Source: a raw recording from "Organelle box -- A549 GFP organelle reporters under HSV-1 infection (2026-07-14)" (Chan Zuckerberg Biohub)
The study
Live A549 human lung adenocarcinoma cells, each well carrying one GFP-tagged organelle marker, are left uninfected or given mCherry-tagged herpes simplex virus 1 (HSV-1) at MOI 3 and imaged on a spinning-disk confocal.

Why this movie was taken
It is one of 32 infected fields (wells C3, D3) filmed with this marker, alongside 18 uninfected fields (A3, B3), in a collection covering several organelle markers. It was not chosen for what it shows. Four panels of one field: top left, GFP labelled ATG101 (autophagosome formation sites), a doubtful name because the pattern matches EDC4 (P-bodies) on other plates, so lines may have been swapped; top right, label-free phase; bottom left, the virus's mCherry, which fills infected cells; bottom right, Hoechst (DNA). GFP is a maximum projection that may not span the cells' depth; the others are single planes. 0.351 µm per pixel. Seven frames, at 0, 3, 6, 9, 12, 15 and 18 h after virus was added; cells can move, divide or detach unseen between them. Contrast is fixed, with gamma 0.7 for fluorescence; bright parts can saturate. No bleaching, drift or focus correction was added.

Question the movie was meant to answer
Do the GFP marker, cell shape, nuclei and viral mCherry signal change over 18 h after virus is added, and if so when and in which cells?

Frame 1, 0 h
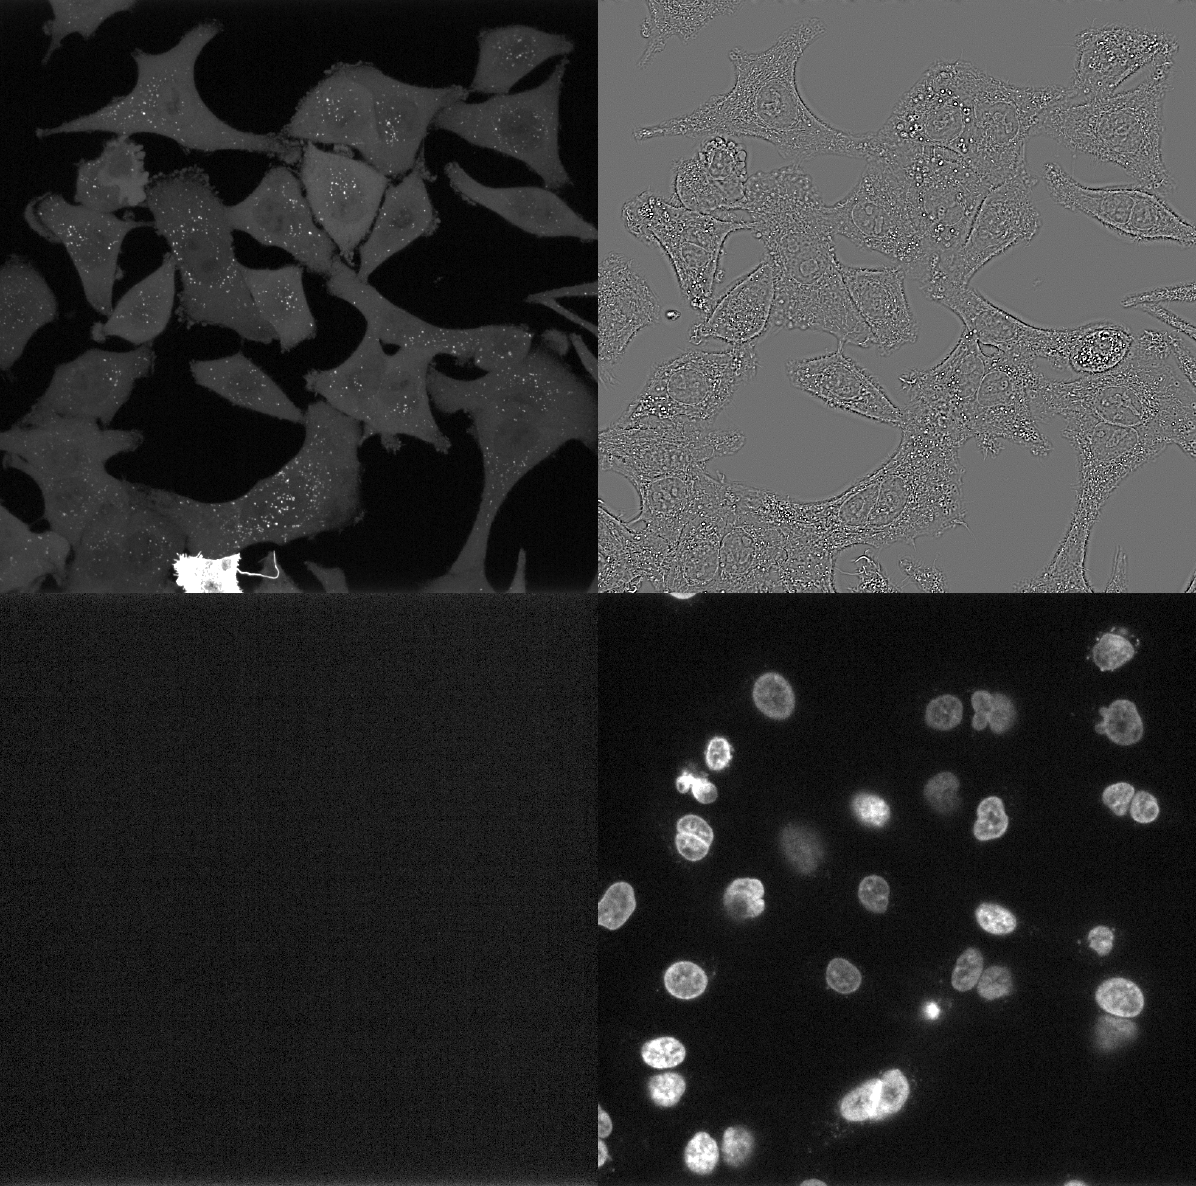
These A549 lung carcinoma cells are about to become HSV-1 factories. In other work, the capsid delivers viral DNA to the nucleus, where immediate-early, early and late genes are expressed in sequence. Viral proteins meanwhile degrade host mRNA and restrain autophagy and stress responses. mCherry should therefore reveal which cells have begun expressing the viral genome, and when.

What the GFP marks is uncertain. ATG101 belongs to the ULK1 complex, which gathers where autophagosomes form, whereas EDC4 scaffolds mRNA decapping in P-bodies. Both can exist as a dispersed pool plus small assemblies, and here most cells combine diffuse GFP with scattered cytoplasmic puncta. The compact, discrete dots fit P-bodies well but cannot settle the identity. Puncta number varies widely before any viral expression, and one saturated cell with a long process probably expresses far more tagged protein, so each cell needs its own baseline.

No cell yet shows mCherry above background, as expected before viral gene expression. Most cells are spread and attached, with protrusions and oval nuclei containing textured chromatin. The culture is not uniform, though: several nuclei are lobed or paired, a few are compact or fragmented, and some cells hold prominent vesicles or droplets. This pre-existing stress or death cannot be credited to viral replication.

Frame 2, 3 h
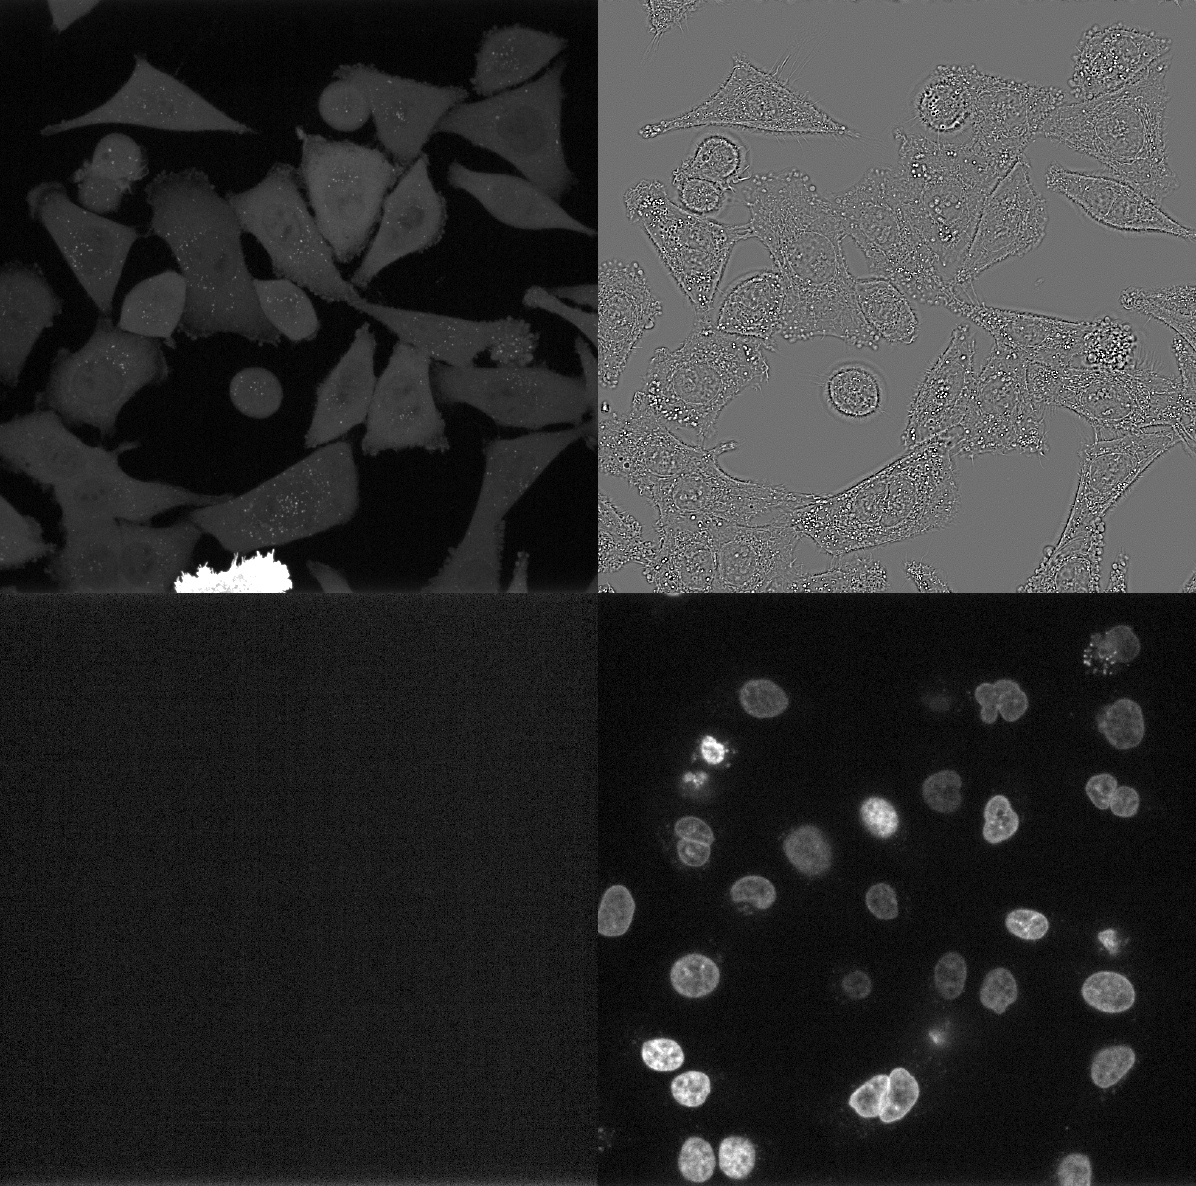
The infection is still silent by the mCherry readout: no cell rises above background, so entry and early viral expression may be under way without enough reporter to detect.

The cells are nevertheless remodelling. A spindle-shaped cell near the centre and a vesicle-rich cell in the upper cluster have rounded up, and their nuclei look faint, probably because they have lifted out of the Hoechst plane. Neither shows condensed mitotic chromosomes, so lost adhesion is likelier than division, though such dim nuclei leave that open. In other work the viral RNase vhs lowers many integrin-adhesion proteins within 8 h (PMC7925104), a plausible route to rounding. Two neighbours whose nuclei lay side by side have drawn apart.

Most cells now hold fewer or dimmer GFP puncta, notably the upper-left cell and the bright cell in the central cluster, while the large lower cell keeps many. Bright puncta fall by about half across the field, but uninfected fields lose at least as large a share over the same 3 h, and their diffuse GFP and Hoechst dim too. The drop is therefore shared by all wells, perhaps through handling, bleaching or focus, and cannot be credited to vhs. The compact and fragmented nuclei at left persist in cells that have rounded but look intact, so whether those cells are dying is unclear.

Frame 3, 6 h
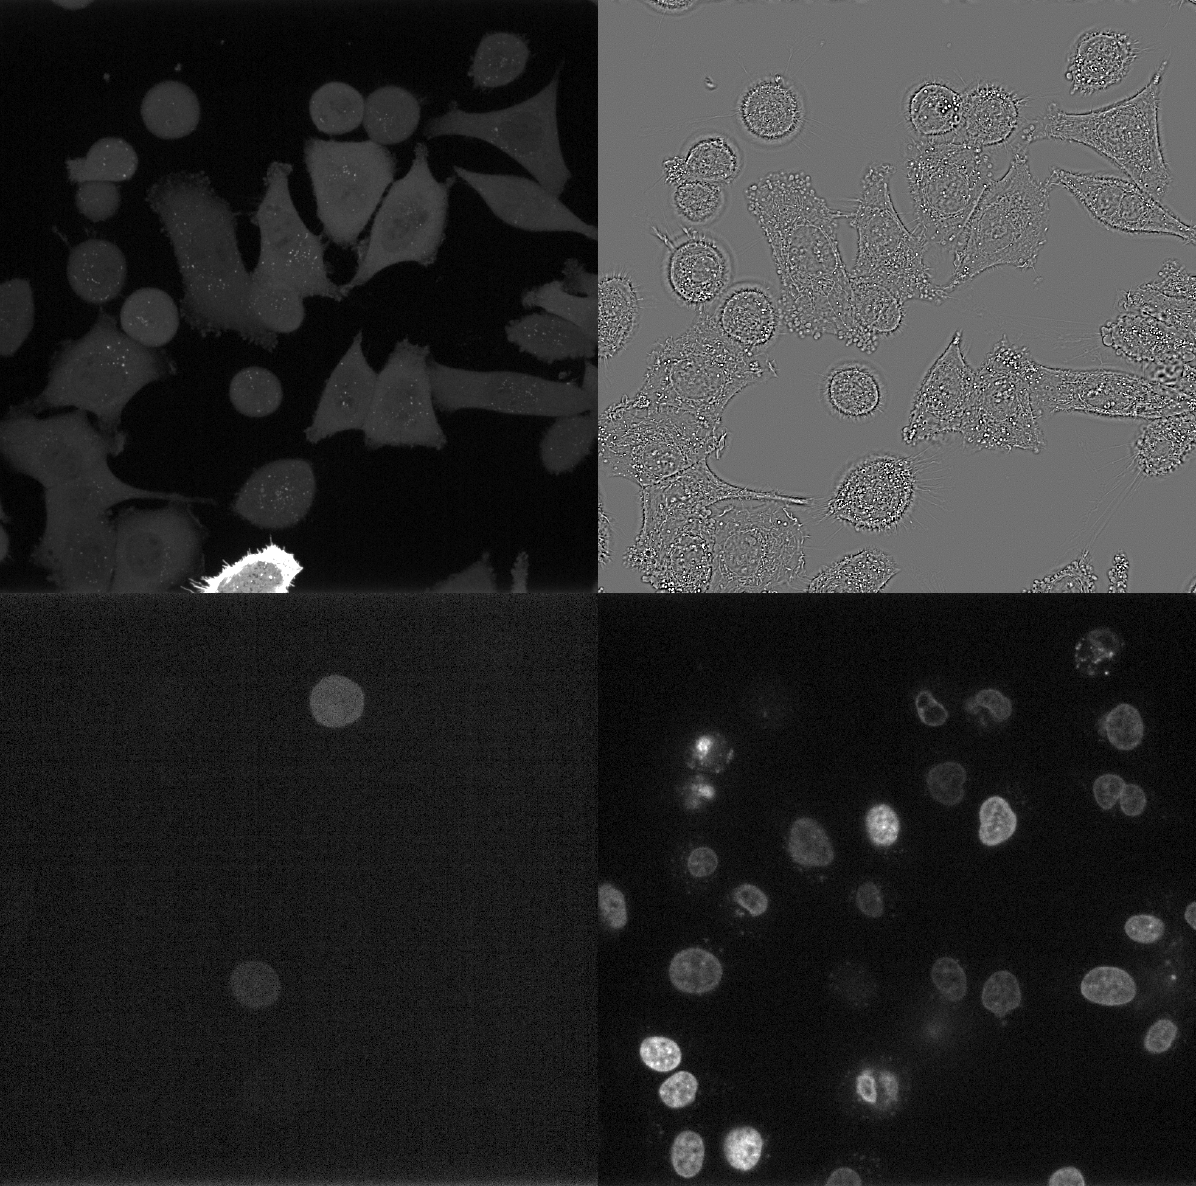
The infection has now become visible: two cells express clearly detectable mCherry, and they are the same two that had already rounded by 3 h. Their rounding therefore looks like an early cytopathic effect that preceded detectable reporter, rather than unrelated detachment. A few more, including the large lower cell and the upper-left sphere, are only just above background.

Rounding is spreading to cells with little or no mCherry. The upper-left cell, the neighbour of the brighter mCherry cell and two cells at left have become spheres, while the large lower cell has contracted, leaving fine retraction fibres. Uninfected A549 cells of the same age keep spreading and round up mainly to divide, so handling alone does not explain this, and some of these spheres are probably infected below detection. Rounding and broken cell contacts are the classical HSV-1 cytopathic effect (PMC10317221). The brighter mCherry cell's nucleus has a hollow centre and bright rim, as do the lower cell's paired nuclei. This fits viral replication compartments pushing chromatin outward, but a shifted optical plane could contribute.

Puncta persist in the contracting lower cell and are conspicuous in a spread central cell, so the infected culture shows no general loss of the GFP bodies.

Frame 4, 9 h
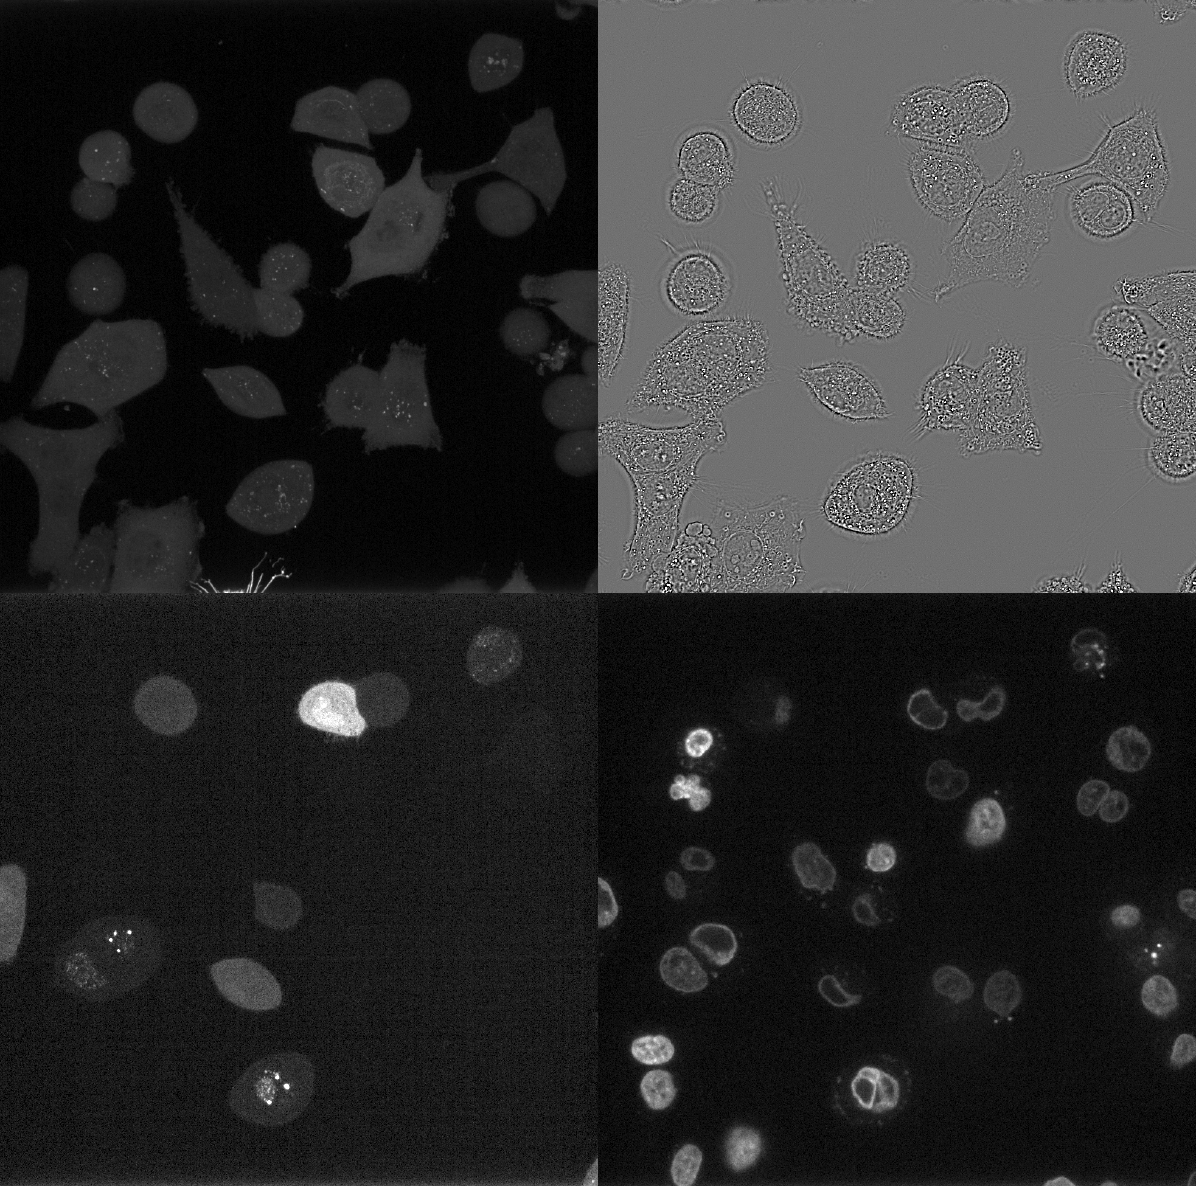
HSV-1 gene expression has spread from two clear cells to about ten, including several that were rounded but dark or barely detectable at 6 h. This supports the idea that they were already infected. Hollow, rim-like or crescent chromatin now marks many mCherry-positive nuclei, including the lower cell's pair. Uninfected nuclei stay filled at this age, strengthening the case for replication compartments displacing host DNA, as described in other work (PMC5378911).

In the lower cell and the left spread cell, mCherry also forms intranuclear grains and bright foci, and the cell in the upper-right corner is granular too. These may be viral assembly sites or reporter aggregates. The left cell now holds two nuclei within one outline, and its rounded neighbour has vanished. That neighbour's diffuse GFP was about a third brighter at 6 h, yet GFP is now even across the whole outline, so the two probably fused and mixed their cytoplasm rather than merely overlapping.

The first two mCherry cells have partly re-spread while brightening, so their rounding was not terminal detachment. Other cells are newly rounded without mCherry, and near the right edge lies a broken-up cell with condensed DNA fragments, probably a death. GFP puncta persist in several infected cells. In the still-dark cell below the brightest one, GFP has gathered into bright rings around the nucleus, and the brightest cell carries a thin perinuclear arc, patterns not found in the uninfected fields examined.

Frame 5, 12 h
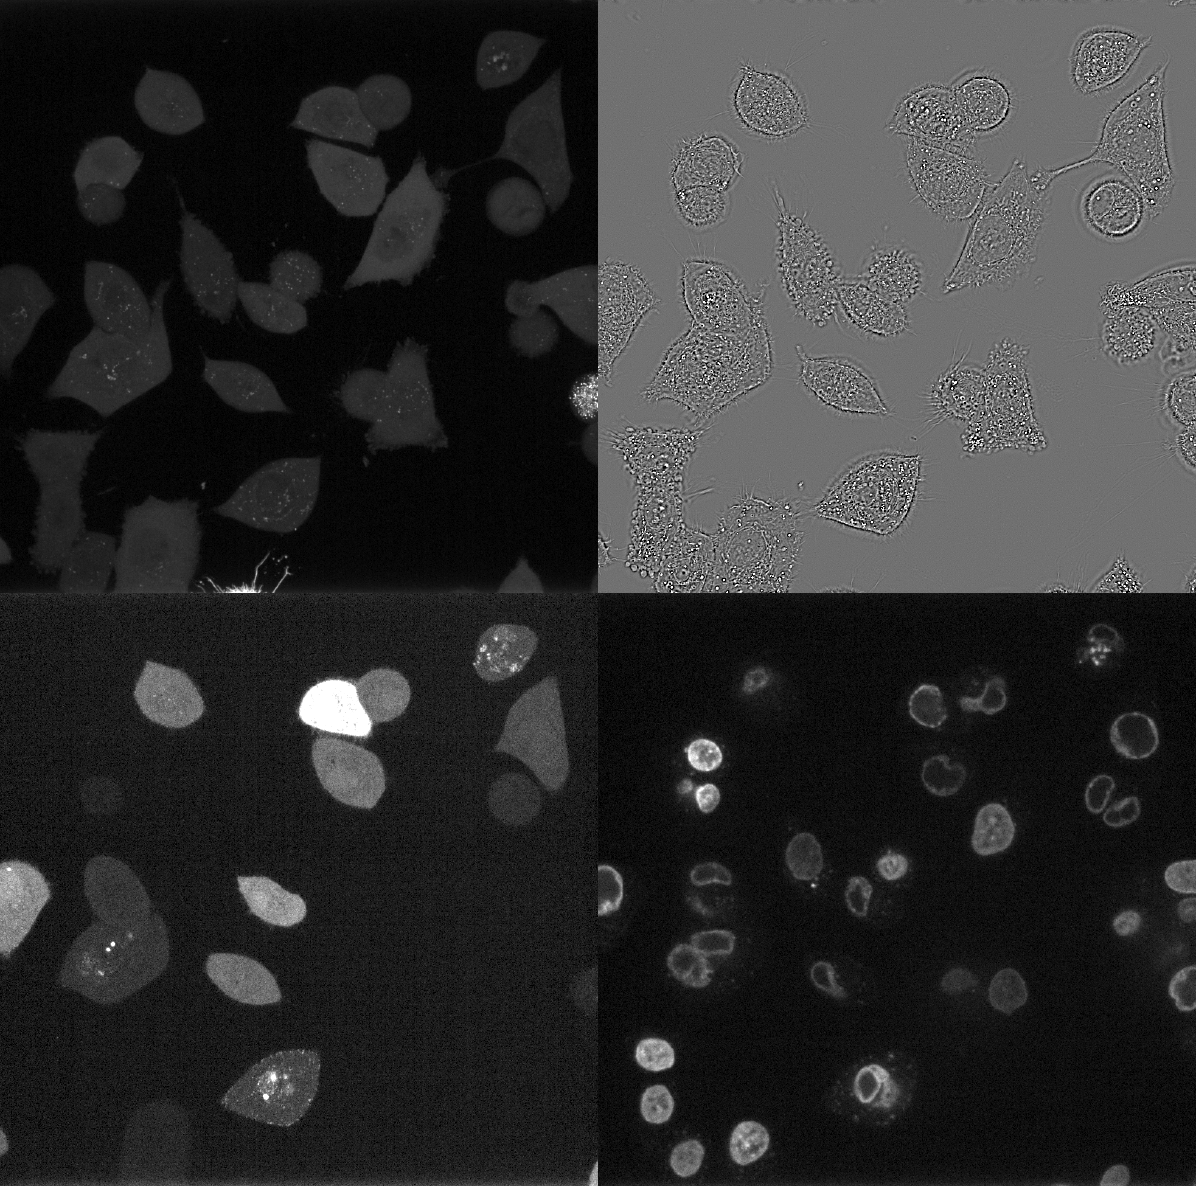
The infection is advancing asynchronously: at least fifteen cells now express mCherry, while those positive at 9 h have mostly brightened. The long-process cell at upper right, barely above background at 9 h, brightened as its textured nucleus became a hollow rim, and its round, binucleate neighbour switched on as both nuclei hollowed. The order of events is not fixed. The round cell above the left binucleate cell had a rim-like nucleus before showing mCherry, so chromatin displacement can precede detectable reporter, whereas a broad lower-left cell now shows faint mCherry around a nucleus that is still filled and textured. Clearly negative cells mostly keep filled nuclei, further supporting replication compartments.

Several infected spheres have re-spread into pointed or oval cells, so early rounding is partly reversible, probably through renewed adhesion and cytoskeletal tension. mCherry grains now reach the lower cell's cytoplasm and periphery, perhaps reflecting particle export, although aggregates remain possible.

The cell below the brightest mCherry cell has lost its perinuclear GFP rings as mCherry appeared, keeping only small puncta, so that reorganisation was transient. Other infected cells retain their puncta, so the response varies by cell. The left cell with the fragmented nucleus now has faint mCherry, so it is probably infected and not simply dying.

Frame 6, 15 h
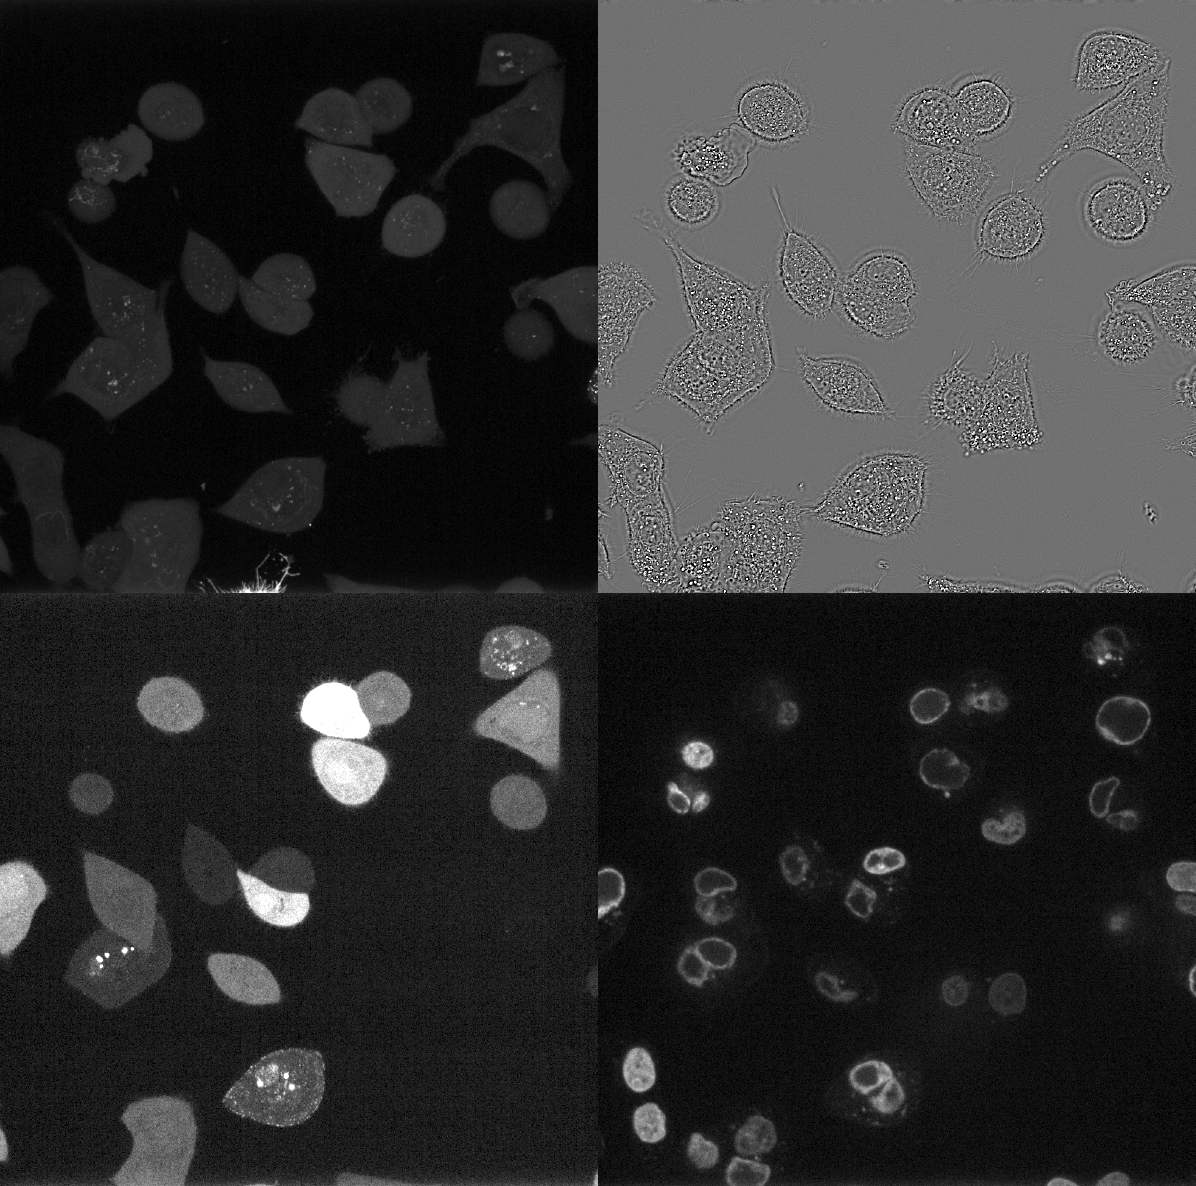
The infection is still recruiting cells. A tapered cell beside the bright central pair and that pair's round partner have switched on mCherry, and over the same interval their filled nuclei became hollow and rimmed, again pointing to replication compartments displacing host chromatin. Slow first infections or spread from early producers could explain such late starts. The partner's sharp mCherry border with its brighter neighbour argues that this pair has not fused, since shared cytoplasm should even out the soluble reporter.

The broad lower-left cell changes most abruptly: its faint mCherry has become strong, and its single filled nucleus has given way to two nuclear profiles, at least one a clear rim. The second could be a lobe newly in focus or a nucleus gained by fusion. The long-process cell and the cell below the brightest one also brighten, and the long-process cell gains a few foci. The fragmented-nucleus cell brightens as one nuclear piece becomes ring-like, strengthening the case for infection.

The spread central cell has rounded without mCherry, probably repeating the early rounding sequence, while the re-spread upper-left cell has rounded again, so recovery can be temporary. GFP gathers into branching threads around the nuclei of the upper-left pair, including its irregular, still-dark member, and into finer loops in the broad lower-left cell. The uninfected fields examined show only dots, so this reorganisation probably belongs to infection.

